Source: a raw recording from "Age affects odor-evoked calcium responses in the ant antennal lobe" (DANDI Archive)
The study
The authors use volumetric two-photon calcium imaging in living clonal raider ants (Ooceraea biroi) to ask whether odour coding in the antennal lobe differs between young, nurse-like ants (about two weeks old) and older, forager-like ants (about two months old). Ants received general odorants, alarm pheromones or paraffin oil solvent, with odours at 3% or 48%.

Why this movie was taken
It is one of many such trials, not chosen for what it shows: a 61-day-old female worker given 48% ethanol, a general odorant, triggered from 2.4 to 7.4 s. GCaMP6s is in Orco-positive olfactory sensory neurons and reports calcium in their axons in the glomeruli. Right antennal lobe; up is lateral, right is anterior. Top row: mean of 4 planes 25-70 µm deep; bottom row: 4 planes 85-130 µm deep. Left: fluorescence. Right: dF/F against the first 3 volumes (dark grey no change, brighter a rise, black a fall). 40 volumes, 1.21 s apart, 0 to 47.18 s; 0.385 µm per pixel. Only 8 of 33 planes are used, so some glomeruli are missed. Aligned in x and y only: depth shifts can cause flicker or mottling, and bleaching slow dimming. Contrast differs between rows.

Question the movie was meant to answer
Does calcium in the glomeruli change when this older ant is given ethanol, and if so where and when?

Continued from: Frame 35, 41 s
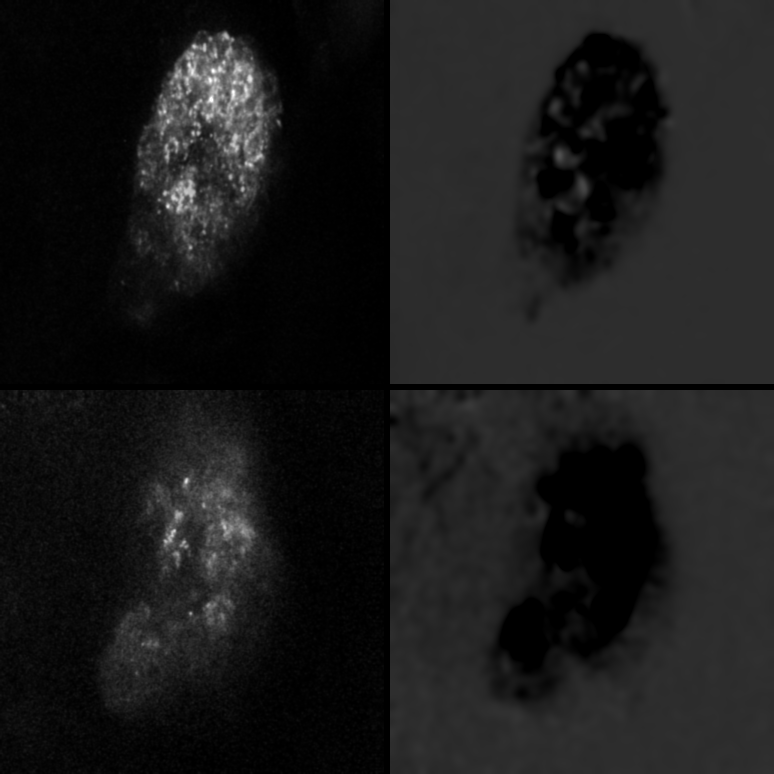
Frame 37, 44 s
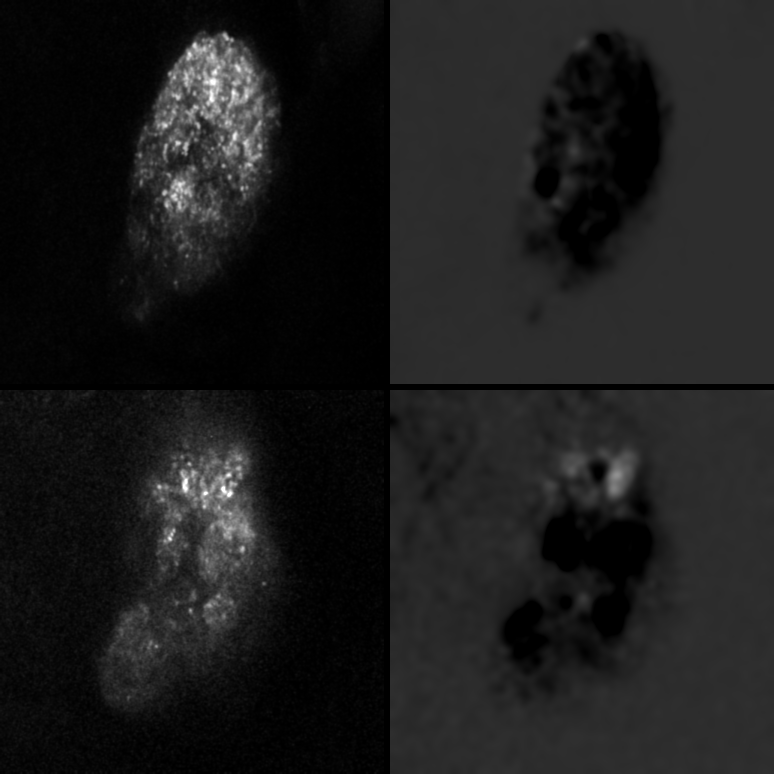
The antennal lobe moves back from its second abrupt displacement, and the deep lateral sensory axons return to the sampled planes ahead of the rest. At 42 s their granular terminals reappear and an anterior patch already exceeds baseline; by 44 s the rise is stronger and spreads posteriorly around the same small unlit gap. A burst of firing could add to it, but structure and signal return together in the familiar pattern, so motion remains the likelier cause, and a rise over 36 s after odour offset is not evidence for ethanol.

The shallow neuropil lags, keeping its displaced pattern at 42 s and only partly recovering by 44 s, with its anterior side still dim. After the 29 s event the order was reversed, so the lobe probably deforms or tilts rather than moving as a rigid block. The round and compact glomeruli and the lateral part of the large posterior-medial one stay well below baseline, consistent with lasting depth drift plus some bleaching, though reduced resting calcium cannot be excluded.

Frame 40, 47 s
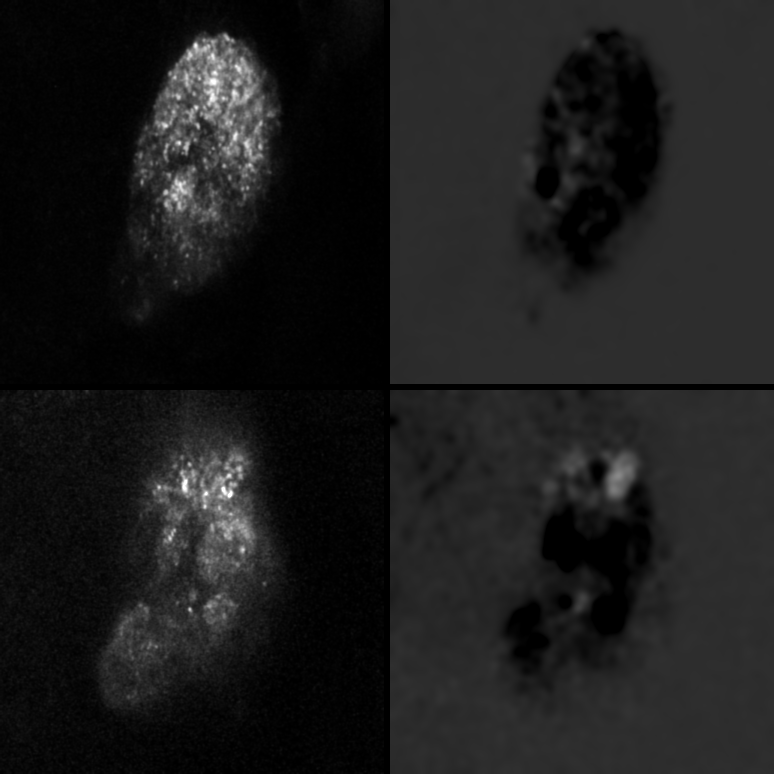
The antennal lobe ends the trial nearly settled, but not back in its starting state. The deep lateral sensory axons hold their raised signal through 47 s, strongest in the anterior patch beside the same small unlit gap, while the posterior patches strengthen slightly at 45-46 s and ease again. A plateau about 40 s after odour offset, with no new pulse, fits terminals lying differently in the planes better than ethanol-driven firing, though spontaneous activity remains possible.

The round and compact glomeruli stay well below baseline, and the shallow neuropil stays patchily dim. The large posterior-medial glomerulus lightens partly at 46 s and darkens again by 47 s, so small shifts probably continue on top of lasting drift and some bleaching. The beaded neurite outside the lobe has not lit again since its single rise at 5-12 s.

For this ant, that neurite gives the clearest stimulus-timed calcium rise, but it lies outside the glomeruli. Within the glomerular neuropil, the shallow posterior-edge patch at 6-12 s and the deep lateral rise at 7-12 s are candidates for an ethanol response. The lateral group's later recurrences mean this trial alone cannot separate odour-evoked calcium from motion; repeats, solvent trials and depth tracking could.

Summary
Olfactory sensory axons carry receptor activity from the antenna into the glomeruli, where calcium entry, reported by GCaMP6s, drives transmitter release. An odour is represented by which glomeruli become active. Before the trigger at 2.4 s, the lobe was nearly flat. At 5 s a beaded neurite outside the lobe, already faintly visible, brightened about fivefold above its surroundings, then decayed steadily to its pre-odour level by 13 s and did not light again. Patchy dimming at 4-6 s suggested tissue movement. A small shallow patch on the lobe's posterior edge rose at 6 s and peaked at 7 s, about 25% above baseline. At 7-8 s, axons in a restricted deep lateral group of glomeruli brightened, posterior part first, and stayed mostly raised to 12 s. That lateral signal then fell and recovered repeatedly (13-28 s), long after odour offset at 7.4 s. Around 29 and 41 s, most of the lobe dimmed within one volume while its visible anatomy changed, then largely relaxed back, so it was probably displaced in depth. By 47 s an anterior lateral patch remained raised, whereas the round and compact glomeruli and much of the shallow neuropil stayed below baseline, probably through drift and some bleaching.

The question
The movie answers this partly. The clearest stimulus-timed calcium rise, about 2.5 s after the trigger, is in the neurite outside the lobe. It brightened in the same volume in this ant's other 48% ethanol trial, and more strongly with 48% isopropanol, so it is reproducible but not specific to ethanol, and without a solvent trial it could answer the air stream or arousal. In the glomerular neuropil there are two candidates. The shallow posterior-edge patch rises and decays around the odour, and rose similarly in the second ethanol trial. The deep lateral rise at 7-12 s begins about 5 s after the trigger, near nominal offset; the second ethanol trial shows a similar rise, but in both trials it recurs later without a new pulse, and much of it varies together with the lobe's displacement. No lobe-wide excitation appears, and the later dimming is not secure evidence of inhibition. Unsampled glomeruli may have responded, and one ant cannot address age.

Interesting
1. The neurite outside the lobe makes a single calcium rise lasting about 8 s, with its beads in place before, during and after, so it did not simply cross the planes. It could belong to a sparsely labelled neuron responding to odour, air flow, movement or arousal. I am confident about the rise, not about its cause or identity. Solvent trials, tracing through all 33 planes and post-hoc staining could tell.

2. The lateral rise changes its distribution: strongest posteriorly at 8 s, divided around an unlit gap at 28 s, and strongest anteriorly at 38-47 s. An early odour response may therefore be distinct from a later depth artefact or spontaneous activity, although the 16 s recurrence still has the early pattern. Confidence is low. Full-volume registration, repeated ethanol and solvent trials, and a calcium-insensitive reference fluorophore could separate them.

3. The lobe changes abruptly at about 29 and 41 s, adopting a similar deep configuration both times, with the shallow lobe following only partly the second time. Muscle or gut contractions may move the brain between preferred positions. I am fairly confident about displacement, since similar jumps occur late in this ant's other trials, but not about its cause, and two events do not establish a rhythm. Simultaneous video of body movements and faster volumes could test this.

